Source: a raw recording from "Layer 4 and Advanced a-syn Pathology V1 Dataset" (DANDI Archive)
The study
Alpha-synuclein preformed fibrils, which seed Lewy-like aggregates, were injected into mouse primary visual cortex (V1). Neuronal calcium was imaged there in living mice, in layer 4 at 3-6 months after injection and, in another mouse line, at a later stage.

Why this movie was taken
It is one of many runs collected to follow V1 activity after injection; nobody chose it for what it shows. Mouse 1304 (Scnn1a-Cre:GCaMP8s) is at 3 months; the file does not say whether it received fibrils or was a control. This is a spontaneous activity run; no stimulus times are given. Two-photon imaging shows GCaMP8s, mainly in layer 4 excitatory neurons, brighter when they fire; it does not label aggregates. Left: fluorescence, fixed contrast. Right: dF/F above each pixel's 30th percentile in this clip, black 0% to white +57%; fine speckle is noise and embossed edges are tissue motion. Clip 0-59.6 s, 150 frames, 0.4 s apart, each averaging 4 raw frames (10 Hz; raw frames 599-1198 of 3000), so fast events are blurred. Frames were rigidly aligned (shifts up to 3 px), smoothed and downsized; bleaching was not corrected. Scale not recorded; the view may be rotated or mirrored.

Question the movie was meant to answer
What spontaneous calcium activity, if any, occurs in this field, where and when, and is it shared between cells?

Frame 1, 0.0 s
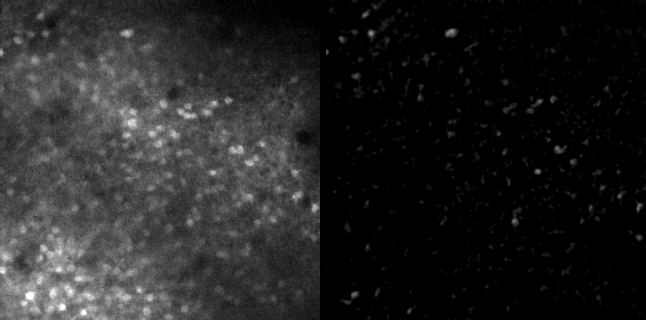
These are layer 4 excitatory neurons in the visual cortex of a living mouse, packed as small round somata in a haze of labelled neurites. In normal V1 they receive visual input from the thalamus, amplify it through connections with each other, and pass it mainly to layer 2/3. When a cell fires, calcium enters through voltage-gated channels and binds GCaMP8s, so its fluorescence reports recent spiking. With no stimulus times given, activity here probably reflects ongoing thalamic and recurrent cortical drive, modulated by arousal. The wider study asks whether seeded alpha-synuclein alters such activity, but this mouse's treatment is unknown and aggregates are unlabelled.

At this moment the network is mostly quiet. A few scattered somata stand above their own baselines, the clearest being an isolated cell far from the densest cluster, while most neighbours stay near baseline, so there is no sign of a population-wide event. The crowded cluster with the brightest resting fluorescence is barely raised in dF/F; its brightness therefore probably reflects expression, resting calcium or optical access more than firing now. Dark, cell-free gaps are probably blood vessels. The many faint specks are too close to noise to count as activity, and one frame cannot separate a brief transient from a slow elevation.

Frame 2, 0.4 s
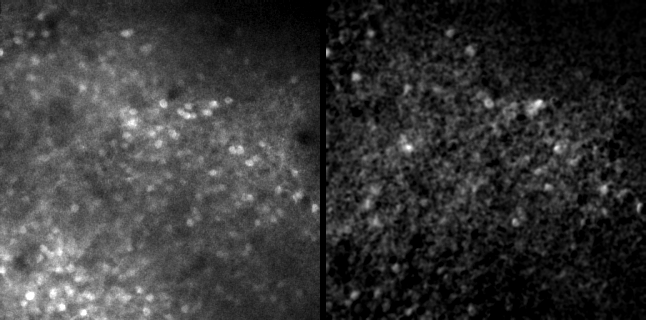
The network has moved from scattered firing toward a shared, low-amplitude activation. Within 0.4 s, dF/F rises modestly through the neuropil across the middle and upper field, and a small set of somata rises well above it: one with little resting fluorescence to the left of the central group, a close group along that group's upper edge, and a nearby ring-shaped cell whose indicator fills the cytoplasm around a dimmer nucleus. These cells probably spiked during a common wave of thalamic or recurrent input, with the haze reflecting calcium in many axons and dendrites too fine to resolve.

Participation is uneven. The densely packed bright cluster changes little, and the isolated cell that led the previous frame has faded, which suggests its signal was a decaying transient rather than a sustained elevation. A slight focus shift could also lift the haze, though it would less easily explain such selective somatic rises. Whether the rise persists should help separate these.

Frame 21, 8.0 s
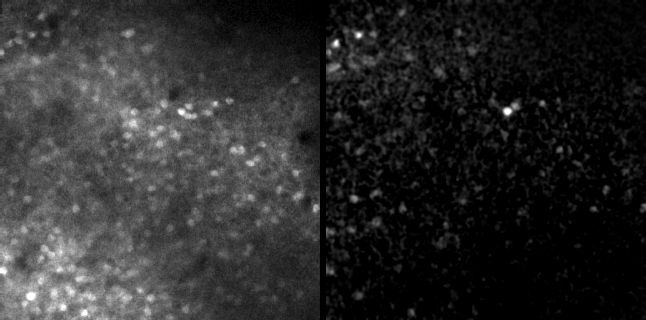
Small, changing sets of layer 4 neurons fire against a neuropil signal that rises and falls every second or two. The cell left of the central group and several dimly labelled neurons further toward that side are raised by 0.8 s, peak at 1.2-1.6 s and decline over the next two seconds. One of them rises again at 4.0 s, suggesting separate bursts.

The broadest co-activation follows at 5.6-6.4 s, as the neuropil signal climbs to its highest level so far. Two adjacent somata in the central group nearly double their fluorescence, while one cell far to the left and another in the right-hand field brighten by about 70%. Shared synaptic drive probably recruited these separated cells.

The central pair rises together and then declines together, one member faster, so that by 8.0 s one is at about a quarter and the other at about a third of its peak. In mouse brain jGCaMP8s loses half its signal in about 200 ms (PMC10060165), so a two-second decline implies continued but slowing firing. It does not show that one drives the other.

At 8.0 s the haze is back at baseline, yet two cells near the upper-left vessel light up, so some firing is independent of it.

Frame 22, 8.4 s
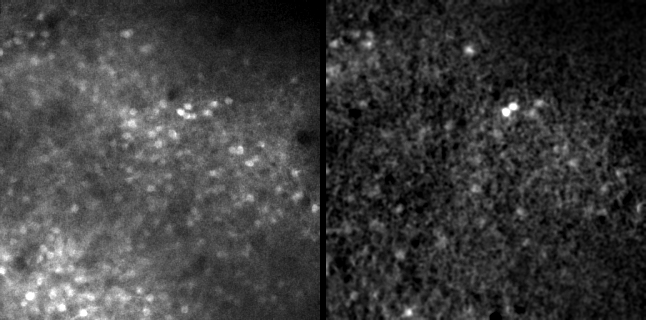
A second brief, shared activation sweeps the network, with a few neurons firing strongly on top of it. Within 0.4 s the neuropil dF/F rises by about a tenth of baseline across nearly the whole field, including lower regions that were almost at baseline. Both members of the central pair, which had been declining, rise again together to about 70%, as expected if common input triggered a fresh burst in each. A dimly labelled cell above the central group and one soma in the bright lower cluster also rise, so that cluster is not silent.

Cells near the upper-left vessel take turns: the two that were bright at 8.0 s dim, while a third beside them rises steeply. Even during a shared rise, individual neurons therefore keep their own timing.

Shared thalamocortical drive, perhaps with an arousal change, could produce this haze plus sparse spiking. The tissue also shifts slightly between these frames, which could add to the uniform rise but would not readily make adjacent cells change in opposite directions.

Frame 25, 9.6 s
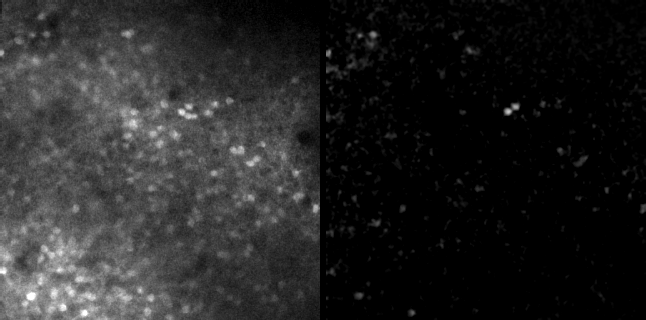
The shared activation ends and the network drops back to sparse firing, though not all cells stop together. The neuropil signal is still high at 8.8 s, thins by 9.2 s, and by 9.6 s has fallen below baseline across most of the field. The second rise therefore lasted only about a second, as expected if a brief burst of common synaptic drive ended and neurites cleared their calcium.

The central pair stays strongly active through 9.2 s, then both cells dim steeply together within 0.4 s. A fall this fast is possible for GCaMP8s once spiking stops. A few somata in the group to their right hold their signal through 9.2 s while the haze is already falling, then fade by 9.6 s. They stand out because their surroundings darken rather than because they newly brighten, so they were probably still spiking as the common drive waned.

The tissue shifts slightly at 9.6 s, so motion may exaggerate the field-wide drop and some of the somatic dimming.

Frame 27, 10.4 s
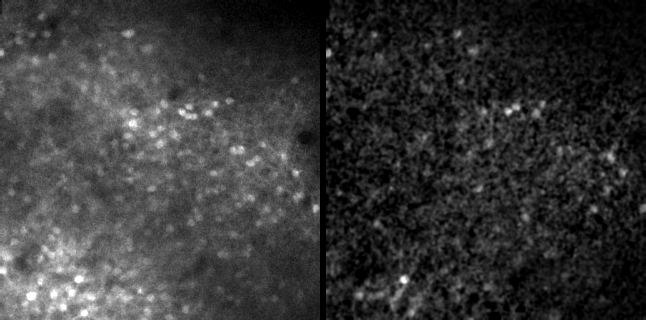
The layer 4 network re-enters a weak shared activation within half a second of falling quiet, now with different neurons standing out. Neuropil dF/F rises across most of the field by 10.0 s and persists at 10.4 s. The quiet at 9.6 s may thus have been a short dip, partly from focus, rather than a clean end to the earlier activation.

The clearest new event is in the bright lower cluster: one soma, unremarkable at 9.6 s, rises steeply by 10.4 s, and a thin process beside it brightens too. This probably reflects a spike burst, with calcium also entering a dendrite, though the process could belong to another cell. Near the far-right vessel, somata and a fine neurite brighten at 10.0 s, and the somata remain raised.

The central pair stays moderately active while neighbours to its right join by 10.4 s. Common input could recruit these separate groups, but motion could mimic the uniform haze more easily than the isolated lower soma.

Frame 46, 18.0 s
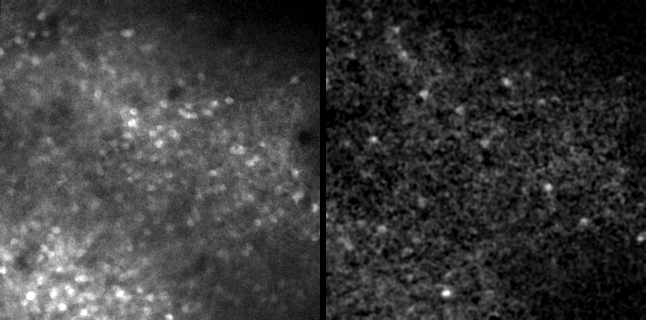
The active set turns over almost completely, with layer 4 neurons taking turns rather than firing as a fixed ensemble. Near the top of the field, one soma is strongly raised around 11.2-11.6 s and fades by 12.8 s, just as its neighbour becomes brighter. They could share input while spiking at different times, but the sequence does not show a connection between them. An isolated neuron in the sparse lower-right field is also moderately active from 11.6 s to about 15 s, while the central group is quiet by 14.4 s.

A different neuron at the edge of the bright lower cluster then appears at 14.4 s, peaks near 15.2 s, dims slightly at 16.4-16.8 s and is brighter again at 17.6 s, suggesting repeated bursts.

The neuropil signal surges across nearly the whole field at 13.2 s and again at 16.0-16.4 s. During the second surge an upper-left soma with an attached process and a cell on the left both rise steeply, the former almost doubling its fluorescence. Common input probably recruited them, while the central pair stays quiet. By 18.0 s activity is scattered across well-separated somata over a moderate haze.

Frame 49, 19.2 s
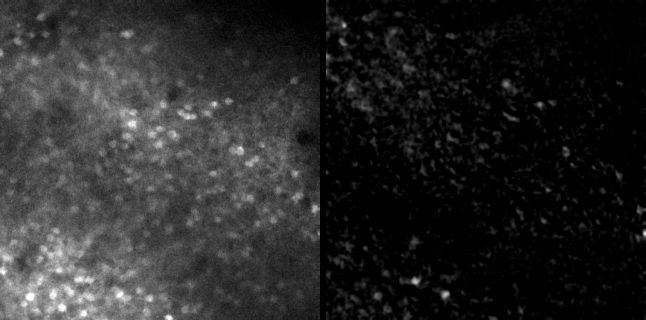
The layer 4 network sinks into another quiet phase, but a few neurons keep firing or start as the rest fall silent. Most of the scattered somata active at 18.0 s, including the clear one on the right side of the field, drop sharply by 18.4 s as the haze thins. Short bursts followed by GCaMP8s releasing calcium could explain this, though a focus change may exaggerate so simultaneous a loss.

The repeatedly bursting neuron at the edge of the lower cluster stays bright through 18.8 s and only dims by 19.2 s, so its firing outlasts the shared activation. As it dims, a neighbour in the same cluster lights up while the surrounding neuropil is near baseline, which suggests its own spiking rather than common recruitment. A soma above and to the right of the central group also stays moderately raised.

Neuropil signal lingers longest in the upper left, so the decline is spatially uneven, perhaps reflecting regional input. Tissue motion at 19.2 s makes fine curved edges elsewhere unreliable as activity.

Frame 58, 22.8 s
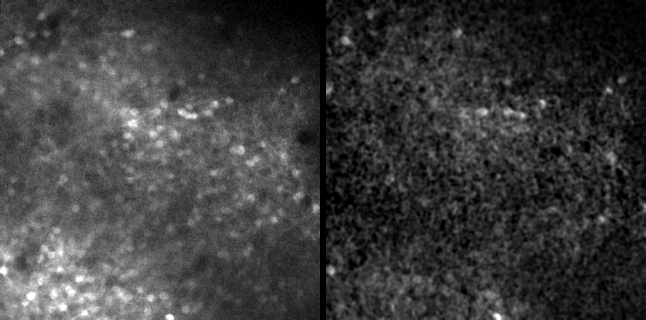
The layer 4 network falls to its quietest state so far, then enters another shared activation within about two seconds. By 20.8 s almost the whole field is below baseline. In the lower cluster, the neighbour that lit up at 19.2 s is gone by 20.4 s, so its firing was brief, whereas the repeatedly bursting neuron beside it fades slowly and is the last of the cluster still visible. An isolated cell on the left flares only at 19.6-20.0 s, consistent with a brief burst.

Recovery begins locally: a few upper-central somata rise at 21.6 s. Neuropil signal then returns, mainly in the upper field and the lower cluster, at 22.4 s and spreads nearly everywhere by 22.8 s, as a row of somata along the upper right of the central group brightens. Common synaptic drive, perhaps with arousal, could recruit both. The row's streaky band suggests tissue motion contributes.

A soma above and to the right of that group stays weakly raised through the silence, but it lies beside a vessel, so vessel or tissue shifts may contribute.

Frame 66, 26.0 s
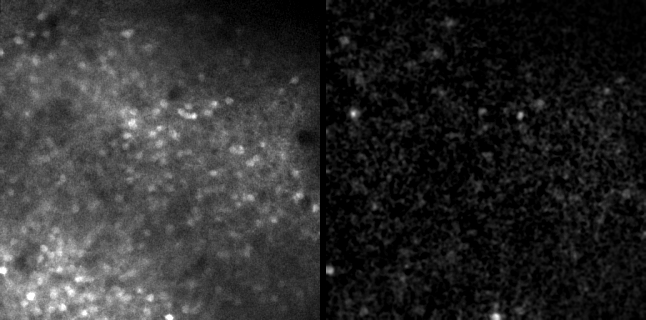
Two layer 4 neurons along the upper edge of the central group fire strongly through the fluctuating shared activation, then quieten. Both are compact, bright somata by 23.2 s, so the streaky row at 22.8 s included real firing, not only motion. They stay high at 24.0 s although the neuropil signal has dropped across the field, and again as it rebounds at 24.4 s. Sustained spike trains could hold their calcium up between brief pulses of common input, though focus shifts may also explain such fast, field-wide haze changes.

Weaker somata below and left of the group join around 24.4 s. By 25.6 s the haze is low and both strong cells have dimmed, the left one further by 26.0 s, probably as firing slows and calcium is cleared.

An isolated cell near the left side starts at 24.4 s, dims at 25.6 s and brightens again at 26.0 s in near-silent surroundings, suggesting separate bursts. A soma cut by the field's lower border looks raised throughout, but it stepped up abruptly earlier and shows no distinct transients, so it cannot be read as steady firing.

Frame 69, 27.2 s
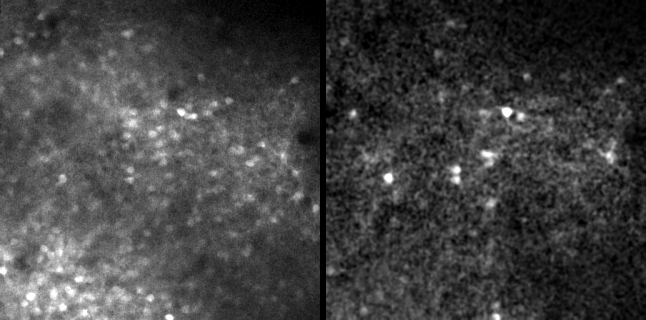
The layer 4 network drops almost silent and then recruits a scattered subset of neurons nearly together, the clearest shared somatic onset so far. At 26.4 s nearly the whole field is at or below baseline, with only a few somata faintly raised. Neuropil signal returns at 26.8 s, along with one soma below the central group and a faint start in a cell to its left.

By 27.2 s that left cell is strongly active, as are two stacked somata and a close pair between it and the central group's upper edge. On that edge, one of the two neighbours that fired at 5.6-9.2 s rises steeply again, this time beside a different, still-raised cell, so the same neuron can join different partners. A branched signal also brightens near the far-right vessel, probably a soma with neurites.

Common thalamic or recurrent input probably pushed these separated cells past threshold together: about six rise by more than 30% above their surroundings within 0.8 s, somewhat more than chance alignment would usually give, while most neighbours barely join. The tissue is almost motionless here, which makes a movement artefact unlikely for the somata.

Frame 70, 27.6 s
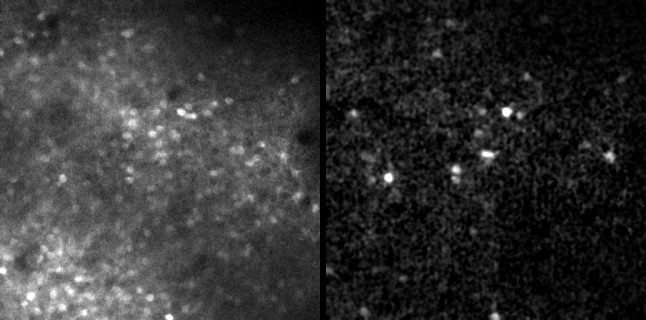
The shared activation lasts under a second in the neuropil, but the recruited layer 4 neurons hold their calcium longer. By 27.6 s the haze has fallen to near baseline across most of the field, while the left cell, the strong neuron on the central group's upper edge and the upper member of the close pair stay about as bright as before. These cells are probably still spiking, or their last spikes were recent enough that GCaMP8s has not yet released its calcium. Thin neurites can clear calcium faster than somata, which fits the branched cell near the far-right vessel: its arms fade more than its soma.

The recruited cells do not decline together. The lower stacked soma, the lower member of the close pair and the upper-edge neighbour dim, and the soma below the central group nearly vanishes, suggesting common onset but different burst lengths. Focus drift could deepen the haze's drop, but less readily explains adjacent cells diverging.

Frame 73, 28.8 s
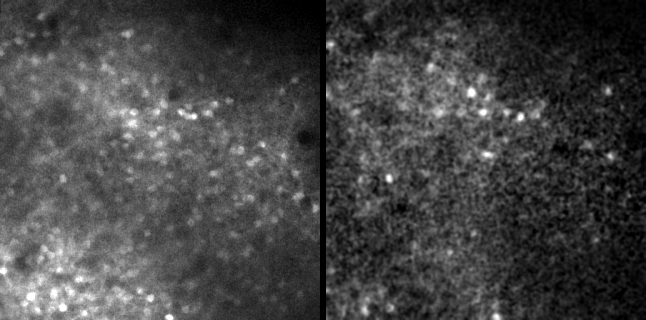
A new shared activation builds over the last one, and the layer 4 network hands its activity to different neurons. At 28.0 s the haze is at its lowest and only cells held over from the earlier recruitment stand out. By 28.4 s neuropil dF/F returns first in the upper left and upper-middle field, then reaches the lower field by 28.8 s. This uneven start would fit regional input better than a uniform focus change, though uneven tissue movement could contribute.

A soma left of the strong upper-edge neuron rises at 28.4 s, and another just above it lights up steeply at 28.8 s, suggesting staggered recruitment. Meanwhile the strong neuron fades, as does the upper stacked soma, while the strong neuron's right-hand neighbour brightens again; dark edging beside this pair at 28.4 s means motion may distort their exchange. The left cell outlasts them, dimming only slightly, probably because its firing continues longer.

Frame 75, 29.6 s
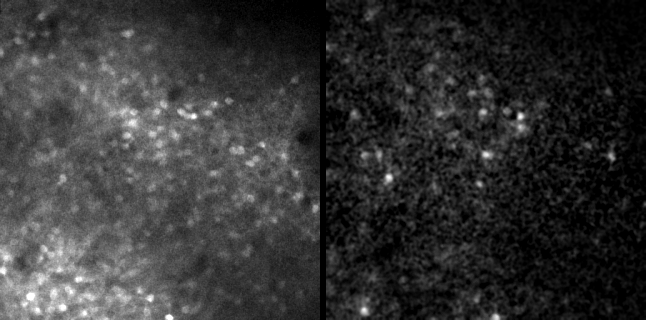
The shared activation breaks up within a second, leaving a sparse layer 4 subset active and a few neurons joining late. Neuropil dF/F thins by 29.2 s and is near baseline across most of the field by 29.6 s. The neuron that had just lit up steeply above the central group dims over the same two steps, so its firing was probably a brief burst followed by GCaMP8s releasing calcium. The left cell stays bright, as does a soma just below the central group, suggesting longer spike trains.

Against this decline, a soma in the lower cluster rises at 29.2 s and remains high. Another farther below the central group strengthens through 29.6 s, as do two weaker cells above the left cell. A neighbour also joins the still-active right-hand upper-edge cell. These delayed rises could reflect recurrent recruitment or independent input. A focus shift may deepen the haze's loss, but less readily explains cells changing in opposite directions.

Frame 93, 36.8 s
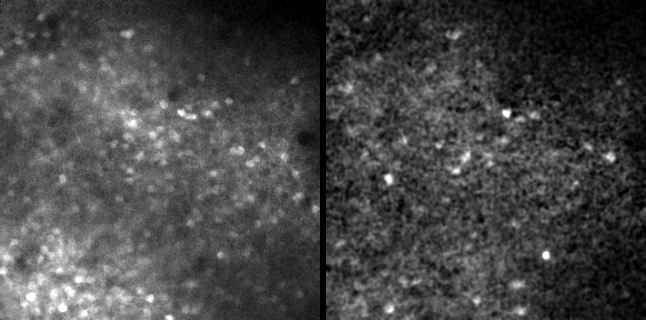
The layer 4 network passes through a brief multi-cell activation, a near-silent trough and a rebound, while one neuron bridges the silence. At 30.8 s several central-group somata and one near the far-right vessel are raised together; most have faded by 32.0 s. A neuron below and left of that group becomes active by 32.0 s and stands out at 33.2 s, when neuropil dF/F is near or below baseline, lowest in the left and lower field. It remains bright through 35.6 s, so sustained or repeated spiking probably holds its calcium up without strong population drive.

A neighbour to its right is strongly active only around 34.4 s. By 35.6 s an upper-edge neuron active at 30.8 s lights up again, the left cell returns, and an isolated, dimly labelled neuron in the sparse lower-right field fires strongly. These three outlast the bridging cell, which dims by 36.8 s as the haze rises nearly everywhere. Shared drive could raise that haze, but dark edging near the upper-edge vessel suggests tissue motion contributes.

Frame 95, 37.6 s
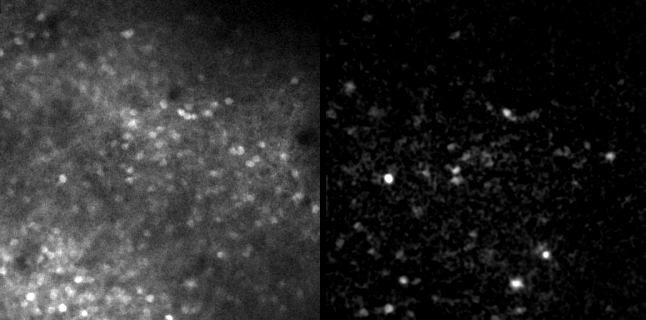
The layer 4 network loses its shared activation just after several neurons are recruited at the haze's late stage, and these then stand out in near-silence. The neuropil signal is already thinning at 37.2 s, when a dimly labelled soma below and left of the isolated lower-right neuron rises steeply from a weak start. The left cell also surges, more than doubling its fluorescence. The neuron that bridged the earlier silence rebounds after dimming, joined by its partner stacked just below, and a soma in the lower cluster brightens. Recurrent excitation or separate inputs could drive these late spike bursts.

By 37.6 s neuropil dF/F is at or below baseline almost everywhere. The left cell and the new lower-right soma have started to decline but stay bright, probably through continued or very recent spiking, while the stacked pair, the lower-cluster soma and the upper-edge neuron dim, so burst lengths differ. The isolated neuron also fades only gradually. The haze's collapse by about a tenth within 0.4 s is fast enough for GCaMP8s after drive stops (its half-decay in mouse brain is about 200 ms, PMC10060165). A focus shift remains possible, but the resting somata keep their pattern and little lateral movement is seen.

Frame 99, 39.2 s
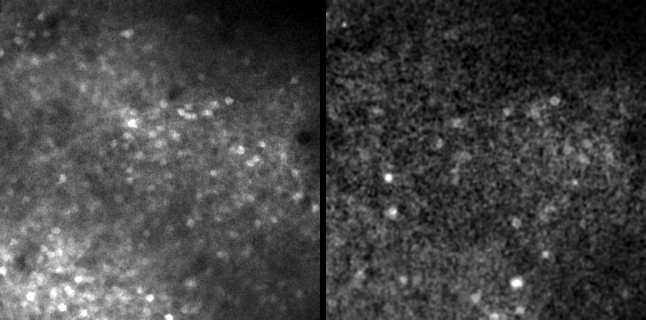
The layer 4 network sinks into a silence of about a second, then a new shared activation builds while a few neurons stay active throughout. At 38.0-38.4 s almost the whole field is below baseline, yet the left cell, the new lower-right soma and, more weakly, the isolated neuron remain raised. In mouse brain, jGCaMP8s signal halves in about 200 ms (PMC10060165), so the left cell, raised since before 35.6 s, has probably kept spiking. Its small dip and the lower-right soma's recovery follow the haze, so overlying neuropil may contribute to both.

At 38.8 s, as the haze starts returning, a neuron just below the left cell rises steeply from nothing, probably a fresh burst. By 39.2 s neuropil signal covers nearly the whole field and somata along the upper edge and right side join weakly, while the stacked pair fades into it. Shared drive could explain this, and field-wide coherent neuropil fluctuations are known from layer 2/3 of mouse V1 (PMC5519560), but a focus change could also lift the haze.

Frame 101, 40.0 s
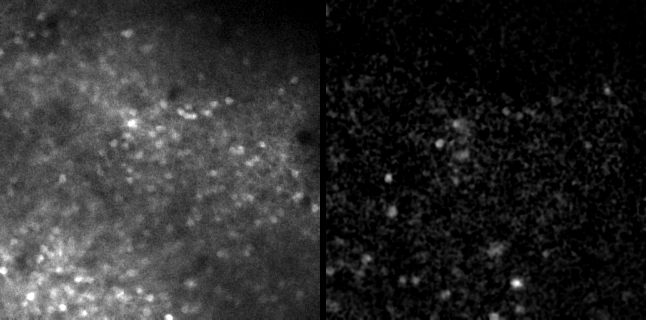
The layer 4 network loses its shared activation again, and the few neurons left above baseline are partly old and partly new. Neuropil dF/F stays high at 39.6 s, then collapses almost everywhere by 40.0 s, most completely in the upper field. The lower-right soma remains the brightest cell, probably through continued or very recent spiking. The left cell and the neuron below it dim but persist, while the isolated neuron and the weak upper-edge recruits nearly disappear.

A soma on the left side of the central group, weak at 39.2 s, stands out as the haze falls, which suggests its own spike burst. Dark edging and smearing there at 39.6 s make its onset uncertain. An adjacent pair in the lower cluster brightens at 39.6 s and soon fades. A diffuse patch above and left of the lower-right soma persists through both steps, perhaps an out-of-focus cell or neurites. Waning synaptic drive could explain the collapse, since GCaMP8s can lose this much signal in 0.4 s; the slight smearing means motion may add to it, though the resting somata look unchanged once the field is dim.

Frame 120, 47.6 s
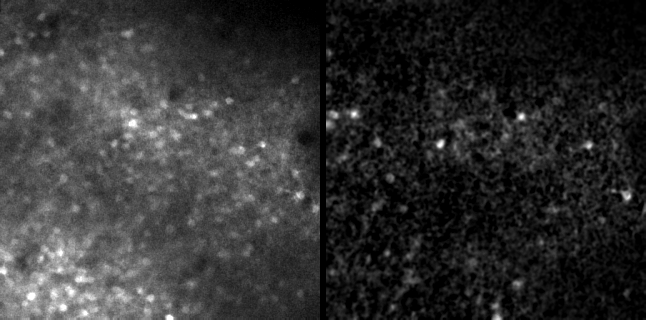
The layer 4 network cycles through two shared activations around a deep trough, and part of the same co-active set appears in both. From 40.8 s to 41.2 s, as neuropil dF/F rises nearly everywhere, the soma on the left side of the central group fires strongly with two neighbours, an upper-edge neuron and one near the left border. The left cell adds a fresh burst at 41.6 s, just as the haze begins to fall, so its long activity is renewed rather than one slow decay. By 42.4 s almost everything is below baseline, except mainly the left and lower-right cells; the lower-right soma has faded by about 44.4 s and the left cell by about 45.2 s.

Different neurons follow: a stacked pair below the central group from 43.2 s, then a soma above the lower cluster and another at the left border by 45.2 s.

At 47.2-47.6 s the left-central, upper-edge and left-border neurons from 41.2 s are bright together again, without the two central neighbours. Shared input may favour this subset, but two coincidences do not establish an ensemble. Dark edging beside the upper-edge cell weakens its evidence, and a focus change could deepen the trough.

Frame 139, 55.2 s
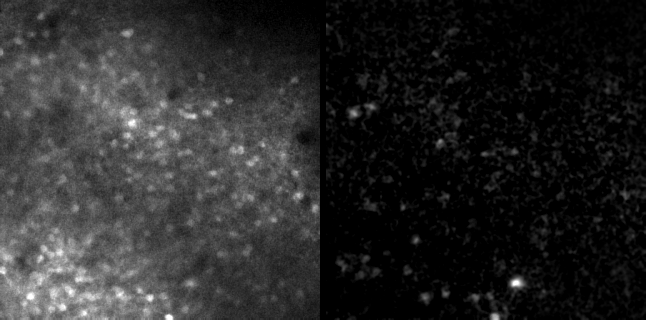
The layer 4 network enters its longest stretch of low activity so far, from 48.4 to 52.8 s, then recovers with a partly different active set. Neuropil dF/F is at or below baseline in most of this time but rebounds weakly at 49.6, 50.4 and 51.6 s, so shared synaptic drive is probably reduced rather than absent. The field's signal has also sunk slowly since the start, so bleaching or drift may deepen the lull.

At 50.4 s the rebound is strongest in the lower field, and a neuron above the lower cluster steps up along with weaker neighbours there. It rises again to its peak at 51.6-52.0 s, then declines and is fading by 54.0 s. Two steps fit repeated bursts of spiking in that cell, largely without a population wave.

By 54.0 s the haze returns, with three somata in the lower cluster and the left-border neuron. The left-central and upper-edge neurons join only weakly, at 54.8 s, weakening the idea of a fixed subset. As the haze thins by 55.2 s, those lower somata dim, while the lower-right soma that was active at 37.2-43 s fires strongly again, so long-silent neurons can return to the active set.

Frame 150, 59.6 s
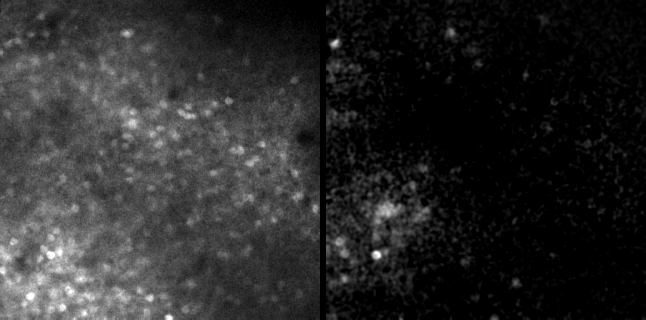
The layer 4 network falls almost silent again, then ends the clip with a local activation rather than a field-wide one. At 56.0 and 56.8 s nearly everything is below baseline; the lower-right soma dims gradually through the trough, probably as its firing slows, while a soma near the left border stands out at 56.8 s. Weak, broad haze returns at 57.6 s and again at 58.4 s, subsiding between.

From 58.4-58.8 s neuropil dF/F rises in a patch just above the lower cluster and intensifies by 59.6 s, when a soma at that cluster's upper edge lights up steeply, with weaker neighbours toward the left border. A separate soma on the upper-left border also fires. The central group stays below baseline. Clustered thalamic or recurrent input could drive neurites and nearby cells together. A uniform focus change would not readily produce so restricted a patch, though uneven tissue movement or an out-of-focus cell could contribute to its diffuse core.

